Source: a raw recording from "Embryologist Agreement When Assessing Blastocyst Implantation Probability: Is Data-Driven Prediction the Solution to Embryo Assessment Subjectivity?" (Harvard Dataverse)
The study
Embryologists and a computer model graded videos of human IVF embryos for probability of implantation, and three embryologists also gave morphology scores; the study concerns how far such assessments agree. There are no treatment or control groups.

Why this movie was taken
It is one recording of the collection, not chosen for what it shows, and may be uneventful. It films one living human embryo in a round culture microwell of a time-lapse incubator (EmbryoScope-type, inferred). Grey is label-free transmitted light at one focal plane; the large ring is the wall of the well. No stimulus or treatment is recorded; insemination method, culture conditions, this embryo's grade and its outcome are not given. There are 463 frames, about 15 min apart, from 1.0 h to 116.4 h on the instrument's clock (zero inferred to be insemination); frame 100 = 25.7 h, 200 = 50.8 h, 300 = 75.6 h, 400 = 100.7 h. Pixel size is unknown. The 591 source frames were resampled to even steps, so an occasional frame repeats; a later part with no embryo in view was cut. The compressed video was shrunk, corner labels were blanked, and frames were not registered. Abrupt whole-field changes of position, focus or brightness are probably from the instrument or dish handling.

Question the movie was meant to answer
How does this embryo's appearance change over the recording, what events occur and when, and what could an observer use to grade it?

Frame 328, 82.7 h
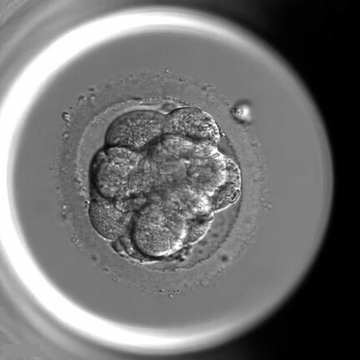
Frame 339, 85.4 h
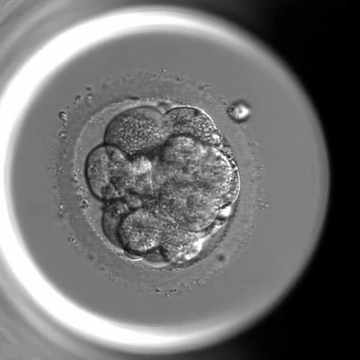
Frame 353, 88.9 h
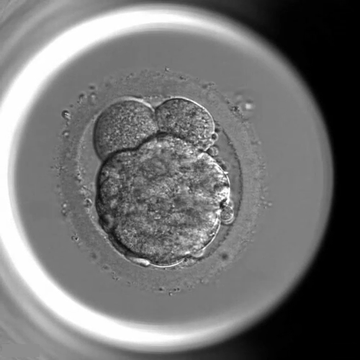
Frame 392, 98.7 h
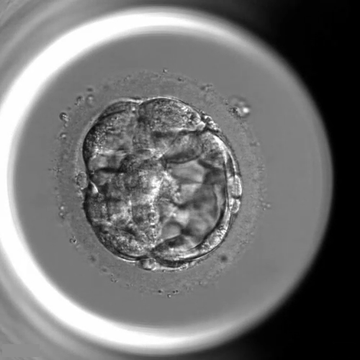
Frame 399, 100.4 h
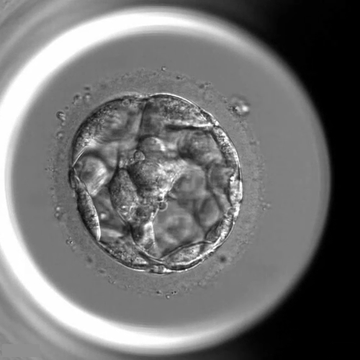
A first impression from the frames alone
Each late blastomere seems to join the compact mass only after its own division. Seen: the lower cell divides by 84.9 h and its daughters blend in by 86.7 h. The left cell probably divides at about the same time and its border flattens between 86.7 and 88.4 h. The large upper-left excluded cell stays round until it becomes two outlines at 89.2 h, and its daughters are hidden by or joined to the mass by 93.9 h. The upper-right cell looks smaller from 89.9 h and flattens from 92.2 h. Established: cells entering mitosis round up and weaken their contacts. Inference: exclusion at 88.9 h may mean the cell still had a division to complete, so compaction could be gated cell by cell. This would explain temporary exclusion without calling the cells defective. Limits: overlap hides some daughters, and the left and upper-right divisions are only probable.

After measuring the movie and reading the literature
Some late embryo cells divide before joining
In one human embryo, three of six outer cells followed clearly divided before merging into the compact ball and a fourth probably did, but two seemed to merge without a visible division, so the record does not support a rule that each cell must divide first.

The test that would settle this, comparing divided with undivided outer cells in many embryos at several focal depths, cannot be run here. What follows is a count by eye from one focal plane.

A human embryo turns a loose cluster of cells into a smooth ball before it becomes a blastocyst. The first reader proposed that each late cell joins the ball only after its own division. Of six outer cells followed, three are seen to divide first, one probably does, and two show no visible division.

The lower cell cleaves at 84.4 h and its daughters lose their borders by about 86.3 h. The left cell splits in the adjacent frame and its outer daughter flattens over about three hours. The upper-left cell splits at 89.2 h, but its daughters remain traceable outside the mass to about 95 h, later than reported, and their final joining is hidden. The upper-right cell probably divides near 90.5 h.

Against 'each', the lower-left cell is squeezed into a crescent and disappears with no furrow seen, and a right-hand cell fades without visible division. Both are partly covered, so hidden divisions are possible. Cells bulge out of the smooth mass and sink back.

In two of three other embryos, borders are blurred before divisions, return, and fade again (BVHL_980; EQWJ_737). In BVHL_980 the one sister pair timed, born at about 71.8 h, merged at 75-76 h and 81-83 h. Division therefore does not set the time of entry; whether it is needed beforehand is not decided by this pair. LIDI_1272 could not be scored.

The simplest account is that asynchronous divisions overlap with compaction: cells round up to divide and flatten afterwards. This mechanism is inferred; no chromatin, adhesion or tension marker was imaged. It agrees with mitotic bulging in compacted mouse embryos (PMC2781390) and with human decompaction and recompaction partly tied to division (PMC9883889). That second paper is the nearest; what is left as new is the order and lag in a few cells.

No averaging or projection was used. Overlap, 15-min steps and compression could hide furrows or borders, but could not make the in-focus lower-cell division; no duplicate frames or brightness steps occur in the window. Automatic outline fits failed and are not used. The record does not mention this, and the source paper was not found.

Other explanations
1. Strict cell-by-cell division gate. For: 3 of 6 cells, plus 1 probable; the BVHL_980 sisters are compatible with it as a necessary step. Against: 2 of 6 merge without visible division (both partly covered); left cell possibly part-joined first; blurred borders before divisions in 2 other embryos. About 10%.
2. Weak bias to enter soon after division. For: about 2 h lag in the lower cell. Against: upper-left daughters stayed visible outside about 5-6 h; one BVHL_980 sister waited 9-11 h. About 20%; it can hold together with the best explanation.
3. Overlap in one focal plane mimics joining or hides divisions. For: daughters at different depths; both exceptions lie in overlapped regions, so this rival weakens evidence on both sides. Against: lower cell's daughters are in focus as their borders fade. About 30% for the upper-left daughters.
4. Excluded cells are defective. Against: at least three of them divide and cells occupy their place in the early blastocyst, but lineage is not traced and ploidy is unknown. About 10%.

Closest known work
Nearest: PMC9883889 (opened; Hur 2023): of 281 human morulae in EmbryoScope 59.8% decompacted and recompacted, 28.5% of those in association with further cell division. Same: independent blastomeres re-entering a human morula, partly tied to division. Differs: scored per embryo, with no per-cell order or lag. Left as new here: only the order and lag in a few cells of one embryo and one sister pair in another.
PMC2781390 (opened): mouse 8- to 16-cell blastomeres round up and bulge in mitosis, mean bulge index 72%. Same: proposed mechanism. Differs: mouse, already compacted.
PMC7571684 (opened; Otsuki 2020): order of the fourth division in human embryos predicts inner cell mass contribution. Differs: fate, not entry into the mass.
PMC10772106 (opened): excluded or extruded cells and ploidy. Differs: no division timing.
PMC7561472 (opened): geometry and YAP; not timing of entry.

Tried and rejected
Automatic circle fits: many stopped at the edge of the search range and radii jumped between neighbouring frames; no number used, so the upper-right shrinkage rests on by-eye widths. Frame difference and focus index serve only to find duplicates and jumps; the rise at f336-337 is too small to detect divisions. LIDI_1272's upper-left lobe shrinks and flattens without a clear furrow, but vacuoles hide borders; not counted. Chance expectation not computed: too few, partly synchronous divisions. The BVHL_980 sister pair was first read as evidence against a gate; it speaks only against division setting the time of entry.

